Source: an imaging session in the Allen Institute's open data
# Twenty-three listeners in motor cortex

When a few neighbouring neurons in the upper motor cortex fire a burst, which cells respond? In this mouse, almost always the same ones. Of 700 active neurons, 23 accounted for 95% of the excitatory responses detected away from the stimulated spot. Each answered many different spots, and each answered late. The rest of the neighbourhood became slightly quieter.

I call these 23 cells listeners. They behave like somatostatin interneurons, inhibitory cells that respond to bursts, although no marker confirms this. Most were quiet at rest, yet all of them became active when the mouse licked for water. The session was designed to study learning in a single neuron, and that neuron showed no lasting gain. What the session shows instead is a probable feedback-inhibition circuit, whose cells are recruited both by light and by behaviour.

## The circuit and the experiment

Layer 2/3 of motor cortex contains excitatory pyramidal cells and a minority of inhibitory interneurons. Pyramidal cells excite one another weakly. They also excite interneurons, which inhibit the surrounding cells. Whether a burst spreads or is contained depends on the balance of these two routes.

The mouse was a female, about four and a half months old. Glutamatergic neurons of the Slc17a6 (VGLUT2) lineage carried the light-gated channel ChRmine and a calcium sensor. A virus added a second sensor, GCaMP8s, to neurons of any type. By design, then, light could fire excitatory cells, while both excitatory and inhibitory cells could be seen. A two-photon microscope imaged one plane 150 µm deep in primary motor cortex, 58 times a second. The field measured about 0.9 by 0.45 mm, on a scale inferred partly from the size of cell bodies. Responses below are percentages of a cell's usual brightness.

A laser stimulated 100 sites, one every 0.6 s, for about 60 ms each and about 44 times per site. The targeted cell responded at 86 sites, and the median target brightened by 137%. Each site was aimed at one neuron but fired on average two to four in the plane, depending on how dim cells are counted. A site is therefore usually a small cluster.

Between two blocks of stimulation came a short rest, 17 minutes of a brain–computer interface task, and another rest. In the task, logged as this mouse's third session, the brightness of one "conditioned" neuron moved a water spout towards the mouth. All measurements here come from this one session.

## Three percent of the cells show nearly all the excitation

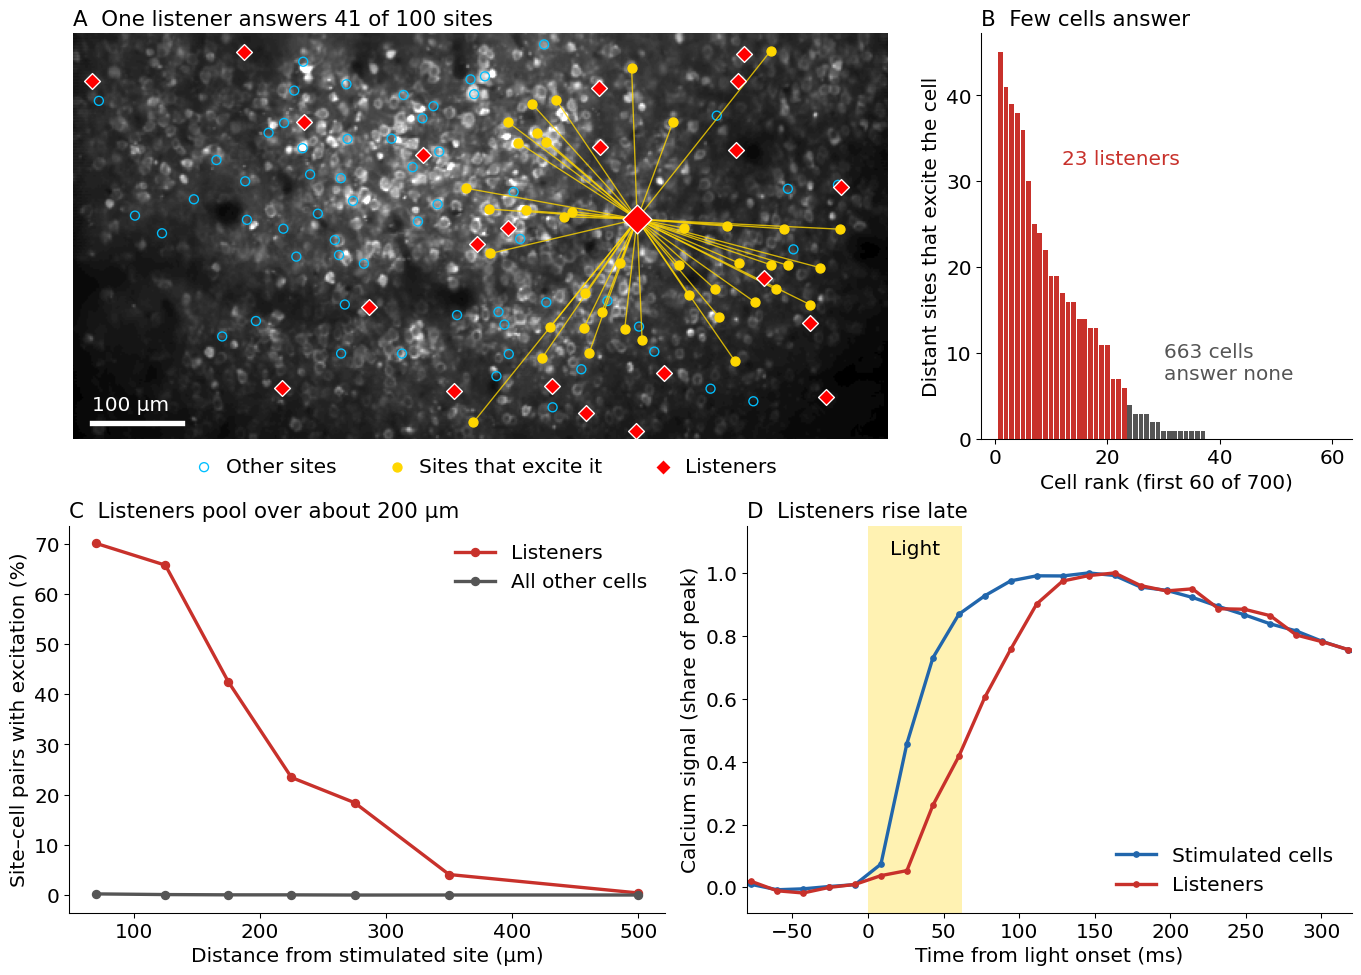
There were about 69,000 pairings of a site with a cell more than 40 µm away, beyond the beam's usual reach. Of these, 508 showed clear excitation, where shuffled trials gave fewer than ten. They were distributed very unevenly (panel B). Fully 663 cells answered no site. The 23 listeners, defined as cells answering at least five, accounted for 483 of the responses. The median listener answered 17 sites and the busiest answered 45.

A listener responded to 57% of the sites lying 40 to 200 µm from it. For all other cells the figure was 0.1%. The chance that a listener responded fell from 70% within 100 µm to 23% at 200–250 µm and 4% at 300–400 µm (panel C). Listeners were scattered across the field, and their territories overlapped. A typical site recruited four or five of them, and 89 sites recruited at least one.

These were substantial responses. The median was 35%, and a typical effective site produced a visible response on about half of its single pulses. Listeners were not simply the easiest cells to measure, since a response that large would have been detectable in 99% of the others. Nor were they a lucky selection. The first block alone picked out the same 23 cells, and they carried 94% of the responses in the second.

The likely explanation is dense convergence of local pyramidal cells onto one class of neuron that is easily brought to threshold. Pyramidal cells presumably excited one another too, but calcium imaging misses inputs that do not cause spikes.

## Listeners answer late, as somatostatin cells would

Directly stimulated cells reached half their peak 28 ms after the light came on. Listeners took 63 ms, and went on rising after the light had ended (panel D above). Small responses were not slow in general: weakly stimulated cells near the beam reached half their peak in 33 ms.

Stray light on a listener's own dendrites is an unlikely cause. In eleven cases the beam fell within 25 µm of a listener's cell body. Four gave no response, and the other seven were still late, at 73 ms.

Less expectedly, recruitment depended little on how many cells visibly fired. Listeners within 200 µm answered in 59% of cases when a site fired one clearly visible cell, and in 49% when it fired three or more. Counting dim cells as well gave only a weak upward trend. The summed response of the stimulated cells also predicted the listeners' response only weakly across sites (correlation 0.26), and hardly at all from pulse to pulse (0.05). One bursting neuron may be enough, or cells above and below the plane may have supplied much of the drive.

Other work suggests an identity. In living mouse somatosensory cortex, one pyramidal spike can fire a parvalbumin interneuron but has little effect on pyramidal or somatostatin cells (Jouhanneau and colleagues, 2018). Synapses onto somatostatin cells facilitate, growing stronger with each spike in a train. In slices, such trains produce inhibition through parvalbumin basket cells within about 6 ms, and through somatostatin Martinotti cells after about 100 ms (Obermayer and colleagues, 2018). A rare cell that pools many neighbours and fires late in a burst fits the second route. This remains an inference. Slower calcium handling in the listeners, or their carrying only the viral sensor, could account for some of their delay.

## The rest of the neighbourhood is suppressed

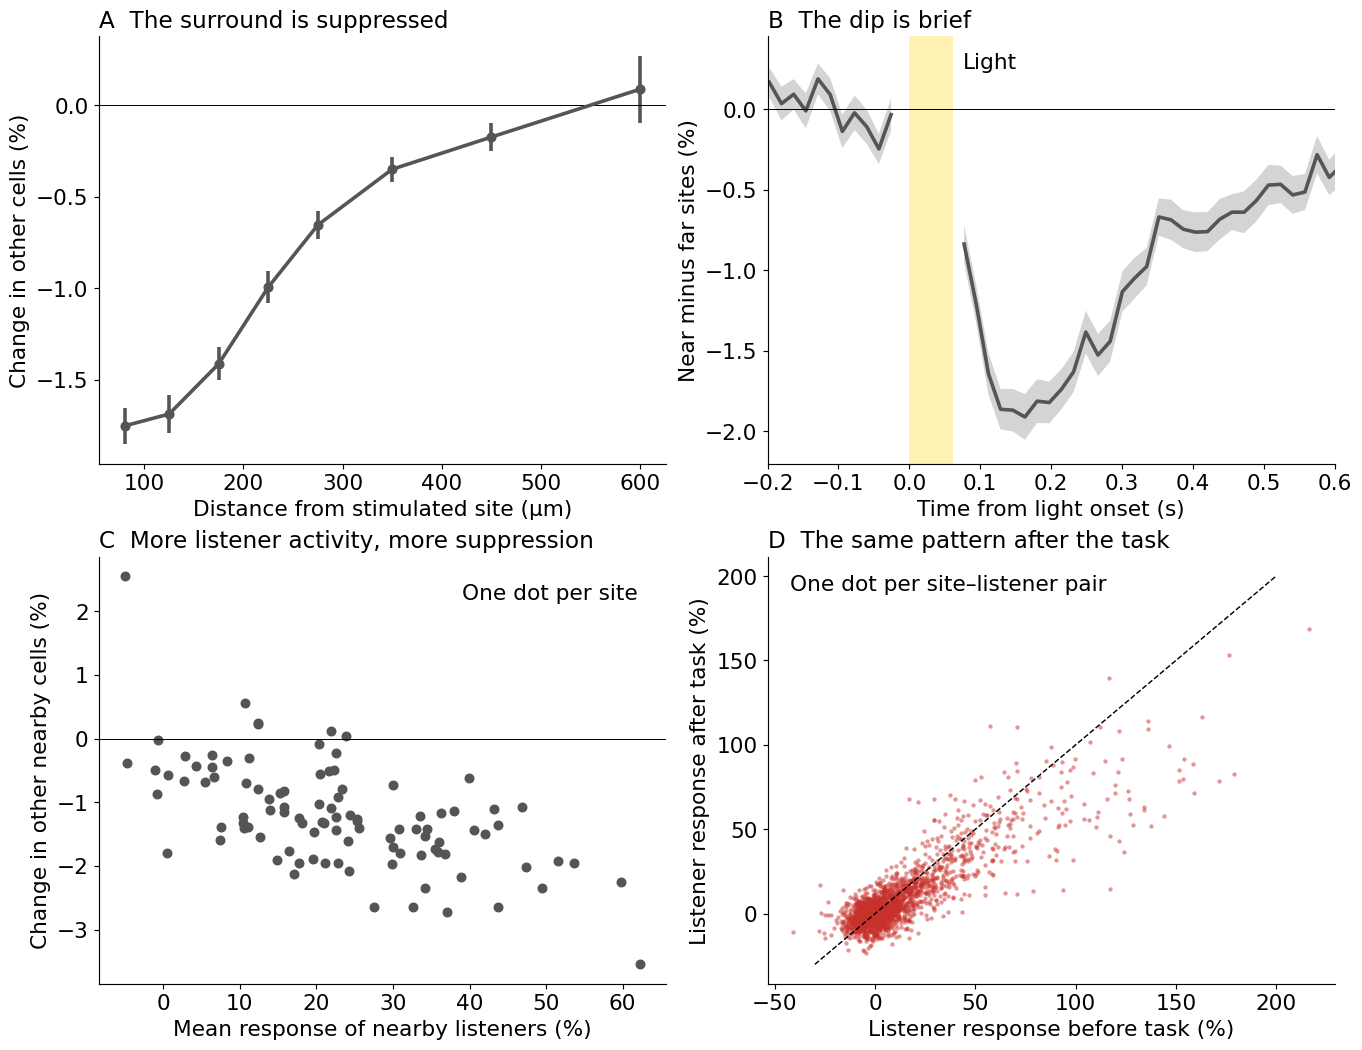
For the other 677 cells, a nearby burst meant less activity. They were on average 1.4% dimmer after stimulation 60–200 µm away than after stimulation beyond 300 µm. The difference was negative in about four cells out of five. It was individually reliable in 20% of cells, against 1% with a reliable change the other way.

Suppression faded over much the same distance as listener recruitment (panel A). It was deepest about 150 ms after light onset, when the listeners' signal peaked, and had mostly gone by the next pulse at 600 ms (panel B).

The dip behaves like lost spikes. It was 2.5% in the quarter of cells most active at rest, 0.8% in the least active quarter, and only 0.1% in patches of tissue with no activity of their own. It was the same with or without correction for background glow.

Sites that drove listeners harder also suppressed their surroundings more (correlation −0.57; panel C). The relation survived allowance for each site's position and the strength of its direct response (−0.45). Listener responses before the task also predicted suppression after it (−0.47), so shared noise does not explain the link.

Suppressive surrounds around stimulated neurons are known from auditory and parietal cortex (Khoury and colleagues, 2025). Here a likely intermediary is visible cell by cell: a cluster fires, four or five listeners in the plane follow, and the neighbourhood dims. The listeners were not themselves manipulated, however. Parvalbumin cells, whose single spikes are hard to image, could be recruited alongside them and supply part of the inhibition.

## Every listener is recruited around licking

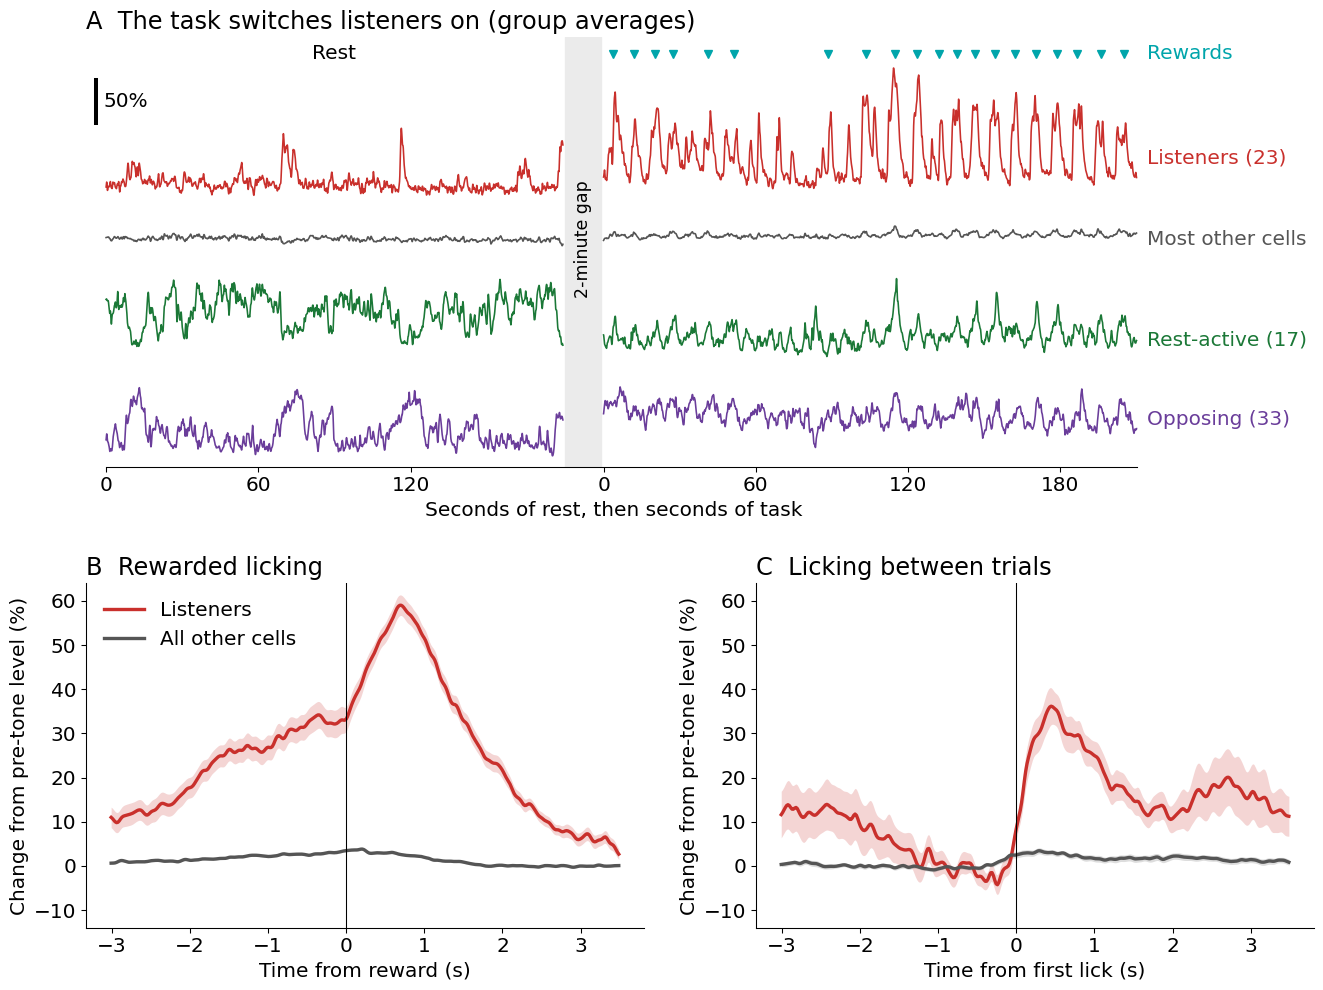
The listeners were identified by stimulation alone, yet they also formed a group during behaviour (panel A). Their median rate of calcium events rose from 1.3 per minute at rest to 6.1 in the task. Across the whole population the median went the other way, from 2.2 to 1.5.

Listener activity climbed as the spout approached and peaked 0.7 s after reward, near the end of the licking bout (panel B). All 23 were reliably brighter after reward than before the trial's starting tone, by 44% on average. The group rose on 84 of 85 trials. Among the other cells, 20% rose and 19% fell, leaving a net change of only 2%. Even among cells matched to the listeners for brightness and signal quality, only 48% rose. The tissue around the listeners changed by less than 1%.

A fresh reward was not required. In 21 bouts of licking between trials, listeners brightened by 28% (panel C). They probably follow licking, or the movement and arousal that accompany it. They were not uniform: three peaked during the spout's approach. Listeners within 200 µm of each other were also more correlated during the task (0.33) than those over 400 µm apart (0.16), as expected if each pools its own neighbourhood.

Why should listeners surge when the average cell barely changes? My guess is that facilitating synapses make them sensitive to a minority of bursting cells, whatever the mean rate. Acetylcholine, which strengthens Martinotti-cell inhibition in slices (Obermayer and colleagues, 2018), could add to this. It does not follow that listeners decide which cells fall silent at reward. Cells that fell at reward were suppressed by stimulation about as much as cells that rose, 1.9% against 1.7%.

## The conditioned neuron fired with licking and made no lasting gain

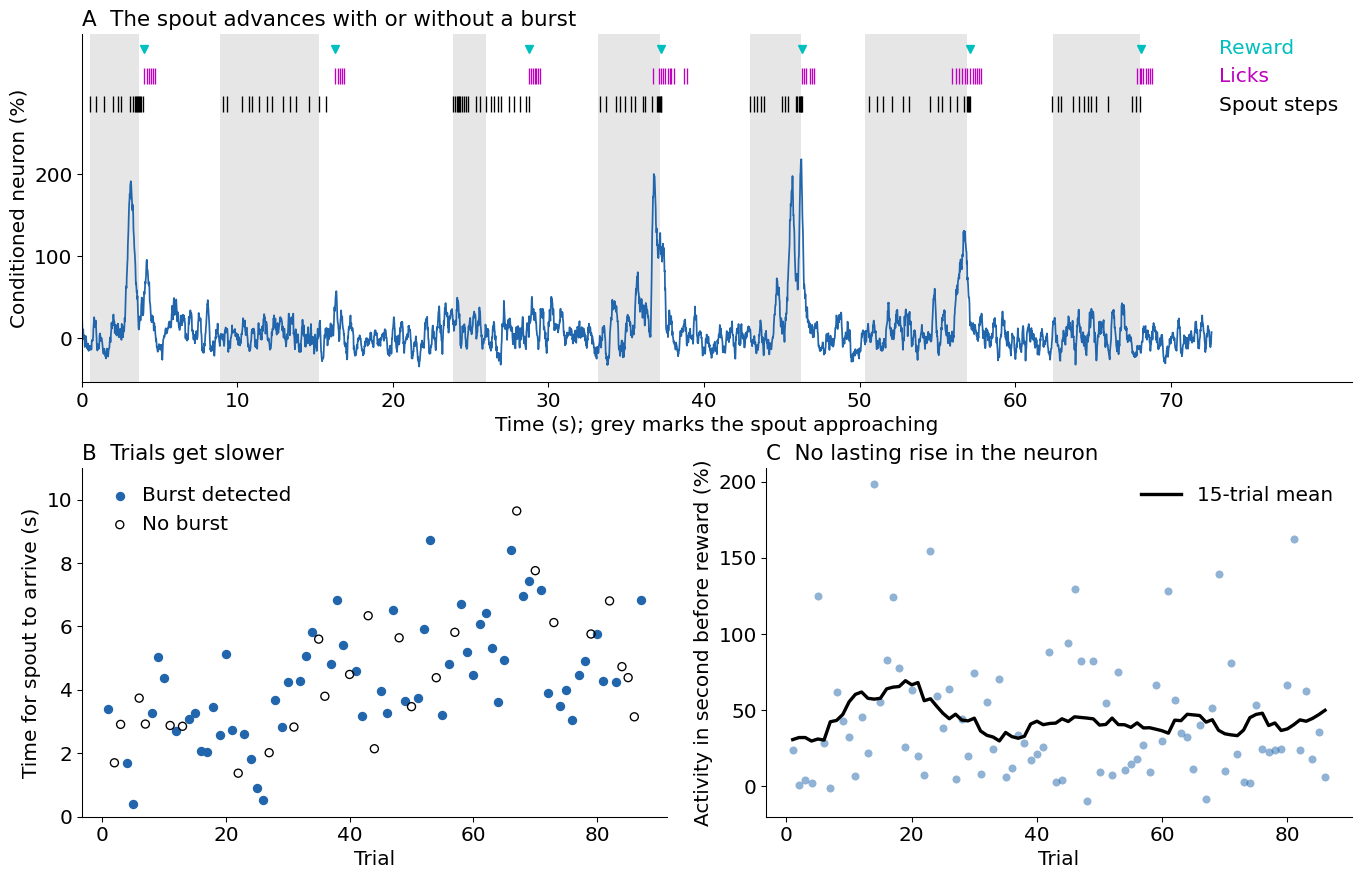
The spout arrived on all 87 trials and the mouse collected water on 86, which looks like mastery. The conditioned neuron did influence the spout. Steps followed its activity by about 0.4 s, and came at up to about 12 per second after a burst.

But the spout also advanced at 2.2 steps per second when the cell showed no detectable event. Those quiet periods supplied 64% of all steps, and 26 rewarded trials were completed without a burst (panels A and B). In the published version of this task, the spout moves whenever brightness exceeds its resting median, scaled to the resting maximum (Daie and colleagues, 2026 preprint). For a cell this quiet at rest, such a rule would probably let noise earn water.

The neuron was certainly engaged. It produced 8.0 events per minute in the task, against 1.5 and 2.1 in the two rests. Of its task events, 63% fell within half a second of a lick, although such moments made up only 24% of the time. The task itself favours this, since a burst brings the spout within reach. But the cell also burst in 9 of the 21 licking bouts between trials, when it could not move the spout, compared with 2% of lick-free intervals between trials.

Its activity before reward roughly doubled between the first ten trials and the next sixteen, a statistically marginal rise, and then fell back (panel C). It averaged 44% in the first half of the task and 42% in the second. Meanwhile the spout's median travel time lengthened from 2.9 s in the first twenty trials to 4.8 s in the last twenty (panel B). The same brightness earned only about half as many steps late in the task as early on, which suggests a change in the apparatus settings.

Daie and colleagues found that, on average, conditioned neurons roughly double their activity by trial 40. A plausible reason why no gain lasted here is that this mouse had no failures to learn from: even the slower spout always arrived.

## The pattern of influence outlasted the task

The sites that drove a listener before the task still drove it afterwards. The two sets of response sizes correlated at 0.87 (panel D of the second figure). Listener responses were 23% smaller in the second block, but the stimulated cells' own responses were 17% smaller, and both had been declining through the first block. Gradual loss of stimulation efficacy or optical drift is the simplest explanation. About one effective pairing in seven changed by more than noise would allow, so changes at individual connections are not excluded.

The conditioned neuron looks like an exception. Its response to direct stimulation grew by 18%, while the median well-driven target lost 16%. However, its baseline brightness above background also grew by 23%, and across targets the change in response tracked the change in brightness (correlation 0.75). The cell probably drifted into better focus.

Like most cells, it was detectably excited by no distant site. Its own site recruited none of the eight listeners within 250 µm, although the cell responded strongly and a neighbour fired with it. Which cells burst may therefore matter more than how many.

## Activity is sparse, and preferences drift a little

A typical calcium event roughly doubled a cell's brightness and lasted about 0.4 s at half height. During the task, a third of the cells produced fewer than one event per minute, and the busiest tenth produced 38% of all events. These figures miss small events, and silent cells were not counted.

Stimulation gives a second view. Of 59 targets that light drove strongly, 33 never produced an equally large event in 24 minutes of rest and task. They could burst that hard but did not, presumably because their inputs were too weak or inhibition too strong. At these sites, the listeners were thus tested with bursts around the top of the natural range.

Nearly half of the cells, 334, varied reliably over the trial. Of these, 77 were most active before the tone, 57 just after it, 89 in the second before reward and 111 after reward. Their time courses correlated at a median of 0.65 between the two halves of the task, compared with 0.76 between alternating trials. The gap indicates modest drift beyond measurement noise, in the cells or in the mouse's behaviour. Two thirds kept the same preferred phase, and only 2% had opposed time courses in the two halves. Listeners held their pattern at 0.92, no better than other cells with equally clear responses.

## Two opposed groups follow the animal's state

Seventeen cells, spread over several hundred micrometres, waxed and waned together at rest with sustained activity (green trace in the third figure). Only two were listeners. The group was dimmer by about 30% of its usual brightness during the task and regained its resting level only about two minutes into the second rest.

Another 33 cells, three of them listeners, did the opposite (purple trace). In both rests they brightened whenever the first group dimmed, and the two group averages correlated at −0.82. They were 16% brighter in the task than in the rest before it. Movement of the brain is an unlikely cause of this see-saw, since bright but inactive patches of tissue changed less than a tenth as much.

One further cell switched between a low state and bright plateaus lasting tens of seconds. It was in the high state for 86% of the first quarter of the task, 42% of the last quarter and 7% of the rest that followed.

Sustained firing of this kind suggests further classes of interneuron, governed by arousal or thirst. That is a guess, since neither pupil size nor body movement was available. Most of these cells were not listeners, so whatever sustains them is probably something other than bursts in a few neighbours.

